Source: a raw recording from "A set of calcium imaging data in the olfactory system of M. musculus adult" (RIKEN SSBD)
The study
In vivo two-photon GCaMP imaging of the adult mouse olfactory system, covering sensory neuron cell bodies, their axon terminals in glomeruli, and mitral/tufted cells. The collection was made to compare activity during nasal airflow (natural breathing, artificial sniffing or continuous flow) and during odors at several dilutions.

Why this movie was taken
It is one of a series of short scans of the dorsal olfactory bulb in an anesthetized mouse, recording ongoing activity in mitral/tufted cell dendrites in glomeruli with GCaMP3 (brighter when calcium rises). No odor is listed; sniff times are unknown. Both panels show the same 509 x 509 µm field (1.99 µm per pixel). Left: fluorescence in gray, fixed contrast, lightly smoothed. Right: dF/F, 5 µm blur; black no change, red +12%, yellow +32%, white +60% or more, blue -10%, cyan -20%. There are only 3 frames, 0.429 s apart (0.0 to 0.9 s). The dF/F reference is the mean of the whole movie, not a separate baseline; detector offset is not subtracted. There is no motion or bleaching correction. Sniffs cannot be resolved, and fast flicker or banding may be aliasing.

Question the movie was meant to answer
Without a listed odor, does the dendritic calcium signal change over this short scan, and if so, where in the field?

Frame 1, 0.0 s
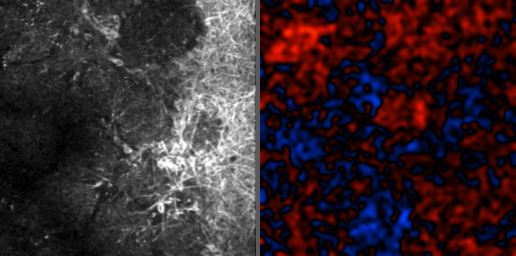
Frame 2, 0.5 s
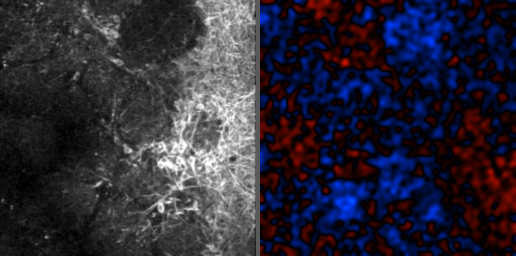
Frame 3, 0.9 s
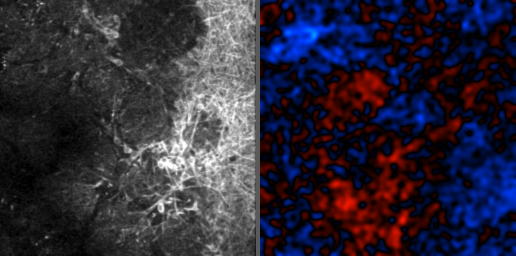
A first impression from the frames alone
Two touching glomeruli change out of step, and the small one fills its outline only at 0.9 s. Seen: the small glomerulus is slightly below its mean at 0.0 and 0.5 s. At 0.9 s it rises to about 5% above, as a compact patch almost filling its outline. The central glomerulus is about 5% above at 0.0 s, falls by 0.5 s and stays low, so the border between rising and falling tissue at 0.9 s runs along the border between the two. Established: sister mitral/tufted tufts in one glomerulus share receptor input, so a glomerulus can change as a unit. Inference: with no listed odor, the two may have different airflow sensitivity or preferred breathing phase, separate spontaneous bursts, or mutual inhibition through short-axon and periglomerular cells. Three frames cannot separate these, and out-of-step sampling of a shared fast rhythm with different phases would look the same.

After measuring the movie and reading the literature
Neighbouring smell-map units flicker out of step
Two touching glomeruli in a mouse's olfactory bulb really do brighten at different moments with no odour listed, but faster recordings from the same dataset show that ordinary flicker, sampled this slowly, commonly makes neighbours look out of step.

What cannot be tested comes first: this is one pair, three frames and no breathing trace, so the cause of its timing is unknown.

A glomerulus gathers dendrites of mitral and tufted cells sharing one receptor input, so it can light up as a unit (established). The reader saw two touching glomeruli brighten at different times. That is in the pixels. The small one reads about -1.4, -2.3 and +3.3%; the central one +3.2, -1.5 and -2.2%. All 12 blocks of the small glomerulus rise at 0.9 s, while 13 of 15 central blocks are below their mean. The gray panel and shared scan rows agree, and the field does not move.

The description needs narrowing. The small glomerulus rises about twice as much on the side facing its neighbour, and the patch runs past the visible outline; only the upper two-thirds of the central one changes. About a third of the central first-frame excess is field-wide. Both are low at 0.5 s, and their correlation is only -0.47. Because the reference is the three-frame mean, a rise in one frame forces dips in the others, so some apparent opposition is built in. The raw brightness still peaks in different frames.

The pair is not special. About 5% of ROI pairs elsewhere in the field differ as much, and in a second field a small bright glomerulus rises while 4 of 6 others sampled fall below their mean.

Two fast strips give the useful test. Sampled every 0.43 s, 6 of 6 neighbour pairs often differ by 7% or more (30-83% of triples), against 0-3% for halves of one glomerulus. In 5 of 6 pairs, activity too fast for the slow scan produces this nearly alone. A stricter story, one breathing rhythm with a fixed offset, has mixed support: 2 of 6 glomeruli have a strong rhythm near 2.9 Hz, 2 have none, and only 3 of 6 pairs, all in one movie, hold a phase relation. That rate lies within the 2-4 Hz given for basic respiration in PMC7378796, but respiration is inferred. Mutual inhibition gains no support, as no strip pair is clearly anti-correlated, though that test is weak.

The probable source paper could not be opened. Odour-free sniff-locking with varied glomerular phase is already in print (PMC7378796). This is a real signal but an ordinary, undersampled example, so interest is low. A fast recording of this pair with breathing would settle its phase.

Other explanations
(1) Independent slow spontaneous changes, ~25%. For: slow activity is 50-63% of variance in 42 A and 42 C, and dominates 1 of 6 pairs. Against: alone it yields no >=7% triple in 4 of 6 pairs.
(2) Mutual inhibition, ~4%. For: opposite signs at 0.0 and 0.9 s, stronger rise near the border. Against: both low at 0.5 s, r = -0.47; detrended zero-lag correlations in strips are 0.44, 0.08, 0.22, 0.18, -0.02, -0.04, so 0 of 6 pairs are clearly negative. Zero-lag correlation is a weak test: a shared rhythm can mask inhibition. No pharmacology exists. PMC6367436 (abstract only) reports strong lateral inhibition to be scarce.
(3) Motion, banding or noise, ~3%: shifts <=0.06 px, row-matched contrast, block test.
(4) Focus change or haemodynamics, ~5%: no calcium-insensitive channel, so not excluded; opposite signs in touching tissue make it unlikely.
(5) Start-of-scan decline or bleaching: explains part of the central fall, not the small rise, which goes against it.

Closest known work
NEAREST, opened: PMC7378796 (passages read). Sniff-locking without odour in anesthetized mice: OSN glomeruli (GCaMP6f, 215 in seven mice) lock to breathing, with peak times and preferred phases plotted across glomeruli; 2-4 Hz given as the basic respiratory rate; cites Iwata 2017. Same: odour-free glomerular rhythm with variable timing. Differs: axon terminals, sniffs recorded, no touching-pair comparison in the passages read. Left as new: only this one undersampled M/T pair, with no new principle.
PMC6597857 (passages read): clean-air inhalation excites or suppresses M/T cells, rarely (<10%); artificial inhalation, cell bodies.
PMC8059884 (passages read): spontaneous glutamate and calcium transients in M/T dendrites of a glomerulus; no neighbour comparison in the passages read.
PMC13116878 (passages read): glomerulus-specific basal activity without odour, uniform inside a glomerulus, reduced by anesthesia; steady levels, not timing.
PMC3610170 (passages read): sniff-linked M/T calcium, mainly odour responses.
PMC6367436 (not opened; abstract): lateral inhibition sparse. PMC3166066 (not opened; abstract): tests whether receptor neurons drive spontaneous M/T activity.

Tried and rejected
Motion by quadrant: none. Row-wise scan delay and banding: contrast persists in shared rows and after row-median removal. Color-map artefact: gray panel gives the same signs. Noise: block and interleaved-half tests agree. Exceptional antagonism: rejected as unusual. A universal 2.9 Hz rhythm with fixed phase: not upheld (2 of 6 glomeruli strong, 3 of 6 pairs phase-related).
Could processing have made it? The dF/F reference is the mean of only three frames, so each pixel must average zero: a rise in one frame forces lower values in the others. The small glomerulus's dips at 0.0 and 0.5 s are therefore not independent events, and part of the opposite-sign look is built in. The timing difference itself is not: the raw gray values differ (small 31.1, 30.6, 33.7; central 48.7, 45.5, 44.9). The 5 um blur cannot produce a roughly 100 um patch. The three-frame excerpt and 0.43 s sampling can turn fast activity into apparent slow opposition. Detector offset is not subtracted, so percentages are approximate, as is the color decoding. ROIs were hand-placed; field pairs and triples overlap, so their fractions are descriptive.

